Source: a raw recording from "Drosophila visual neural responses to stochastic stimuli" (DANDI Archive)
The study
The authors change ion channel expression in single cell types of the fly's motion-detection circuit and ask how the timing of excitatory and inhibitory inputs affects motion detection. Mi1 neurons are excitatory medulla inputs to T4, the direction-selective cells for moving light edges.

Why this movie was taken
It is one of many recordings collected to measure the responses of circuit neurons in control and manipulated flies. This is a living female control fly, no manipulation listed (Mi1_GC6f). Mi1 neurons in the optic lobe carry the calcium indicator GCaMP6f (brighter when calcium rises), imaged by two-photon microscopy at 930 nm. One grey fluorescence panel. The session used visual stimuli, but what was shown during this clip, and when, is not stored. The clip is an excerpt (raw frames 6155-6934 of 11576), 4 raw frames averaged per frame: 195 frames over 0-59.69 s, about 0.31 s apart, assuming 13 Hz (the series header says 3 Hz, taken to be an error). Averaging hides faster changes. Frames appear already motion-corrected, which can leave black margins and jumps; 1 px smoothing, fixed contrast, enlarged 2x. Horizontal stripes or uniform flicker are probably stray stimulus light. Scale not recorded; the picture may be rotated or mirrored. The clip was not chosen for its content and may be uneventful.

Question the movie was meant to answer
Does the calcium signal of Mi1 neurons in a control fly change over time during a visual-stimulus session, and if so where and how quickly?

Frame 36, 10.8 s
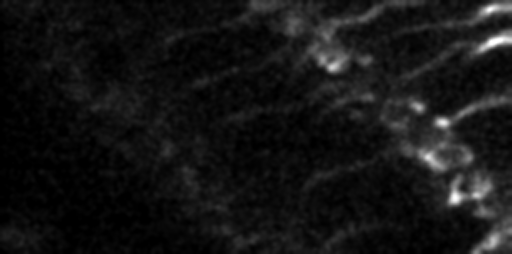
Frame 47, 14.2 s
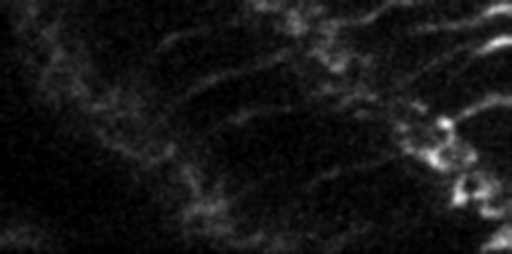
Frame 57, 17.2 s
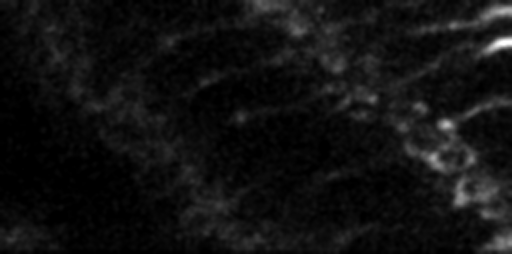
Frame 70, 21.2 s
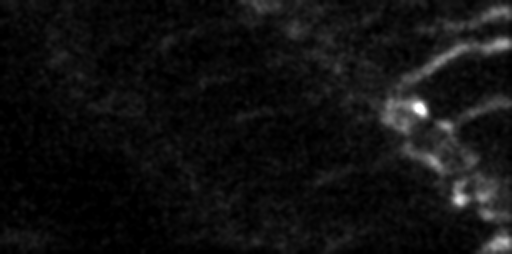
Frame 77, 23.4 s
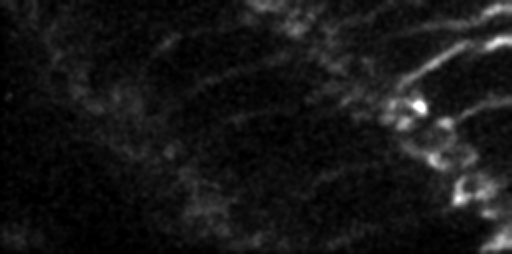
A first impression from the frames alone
Shared and single-column activity alternate: single Mi1 columns peak in the lows of the farther band and fade once it switches on. Seen: single arbors are strongest near 11, 22, 31, 42 and 51-52 s, when the farther band is dim. Several of them fall within about a second of the next shared rise: the upper knob after 23.4 s, the lower knob after 33.5 s, the brightest arbor and an arbor farther up the band after 43.4 s. Layout is largely kept, so defocus is a poor single explanation. Inference: either the stimulus alternates a wide light phase with a local or moving phase, or activity across many columns suppresses individual ones through an inhibitory surround. Antagonistic surrounds are known in Mi1, but switching between sparse and shared states within one plane would be informative. Without stimulus timing the two readings cannot be separated.

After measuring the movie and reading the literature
Mi1 signals follow a ten-second flicker cycle
The shared brightening in this clip follows what appears to be a ten-second cycle of screen flicker and calm, but the single bright columns that seemed to alternate with it did not do so reliably; a second recording of the same fly did contain columns that dimmed in every flicker period.

The first reader saw single Mi1 columns glow when the farther band was dim, and fade when it lit up. The tests that would settle this, stimulus log, receptive fields and GABA block, cannot be run here, and one that could came out against the strong form: after merging ROIs with a shared time course, 0 of 9 units in this clip are lower in flicker in all five cycles; the sparse columns manage three or four of five. Their correlation with the farther band is not significant. What remains is timing: peaks fall in the band's lows 65% of the time against 40% expected (p = 0.007), and 10 of 12 raised column-onset pairs fade, with p = 0.016 or 0.09 by null.

The shared rise itself is solid. It recurs about every 10 s and 4 of 9 units follow it in all cycles (p = 0.007). It is not confined to the farther band: part of the nearer band and some neurites join in.

Stimulus times are not stored, but the darkest pixels fluctuate quickly for 5-6 s and are quiet for 4-5 s, with best period 9.9-10.1 s in 6 of 6 clips. This fly's two clips fit one clock, 11.0 cycles apart. I infer leaked screen light. Averaging four frames can alias the flicker, and the seconds assume 13 Hz; neither readily creates an on/off envelope in all six clips.

The same fly's other recording contains what the reader was looking for: 2 of 9 merged units, holding 15 of 33 ROIs, are lower in every flicker period (p = 0.007), the strongest ROIs falling from about 2.2 to 0.6 of their median within 2-3 s. No units there are consistently positive, so opposite signs in a single plane are not shown; they come from two recordings. None of four clips from other flies has flicker-dim units beyond its null, and in rec_15982575 17 of 18 are positive.

Why those columns dim is untested. They may look off the screen or at other luminance, or be held down by surround or feedback inhibition. The nearest paper opened, PMC13211874, shows C2 feedback shaping Mi1 responses. What is left as new is one recording from one fly. The source paper could not be opened.

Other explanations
1. Sparse main-clip columns are simply irregular and unrelated to the shared rise: not excluded; supported by 0 of 9 units and non-significant correlations; against, peak timing p = 0.007 and fading at 10 of 12 raised onsets. About 50%.
2. Intrinsic sparse/shared network switching: unlikely for the shared rise (fixed 10-s period, one clock across two recordings), about 4%.
3. Focus or registration: residuals below 3 px, and near-band ROIs in one plane behave differently; a small stimulus-locked axial shift is not excluded, about 3%.
4. Stray light or scatter making the shared rise: farther-band rises exceed 100 raw units, dark pixels differ by about 8; about 2%. In the main clip scatter does add to the dark mean.
5. Local luminance or off-screen receptive fields: not excluded; needs the stimulus log and receptive fields. The light leak gives timing only.
6. Surround or feedback inhibition: fits the quick fall at onset in rec_15982421; no direct test, and 0 of 18 units in rec_15982575 show it.
7. Data handling: four-frame averaging hides fast flicker and can alias it, so its amplitude and content are unreliable; it would not readily make a 5-s on/off envelope in six clips. The ROI measurements come from one imaged plane, so no projection is involved. The 60-s excerpt gives only 5-6 cycles. All seconds rest on the 13 Hz rate; at the header's 3 Hz the cycle would be about 43 s.

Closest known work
Nearest: PMC13211874 (opened). GCaMP6f in Mi1: a full-field ON flash gives a transient then a plateau; silencing C2 alters Mi1 timing and gain; C2 is proposed to help establish inhibitory surrounds. Left as new: in one fly, one recording with columns dim throughout every flicker period. I did not see this in the passages read.
PMC6823504 (opened): Mi1 ArcLight and iGluSnFR at ~13 Hz under continuous binary full-field flicker for about 10 min; no calm alternation in the passages read.
PMC8891015 (opened): Mi1 voltage positively correlated with luminance; cells near the screen edge excluded to cover the surround.
PMC11450186 (opened): wide-field pooled normalisation in Tm1/Tm9, not shown for Mi1.
PMC6079023 (opened): Mi1 calcium can drop below rest on hyperpolarisation, by optogenetic L1 drive.

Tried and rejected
Band-versus-band split: rejected. My own first reading, opposed columns in the same plane: withdrawn; no clip passes. Simple correlation: not significant. Median-ROI test on the main clip: -0.00, and at other phases within the wrong-period range. Single-ROI counts overstate independence: 33 ROIs in rec_15982421 reduce to 9 units, 14 of them in one. Positive units there: 0 of 9 in all cycles; the most positive is negative in 1 of 5. GluClRNAi and ShDN clips: 0 units of either sign in all cycles, no genotype claim. Not possible here: stimulus log, full raw recording, receptive fields, GABA block.

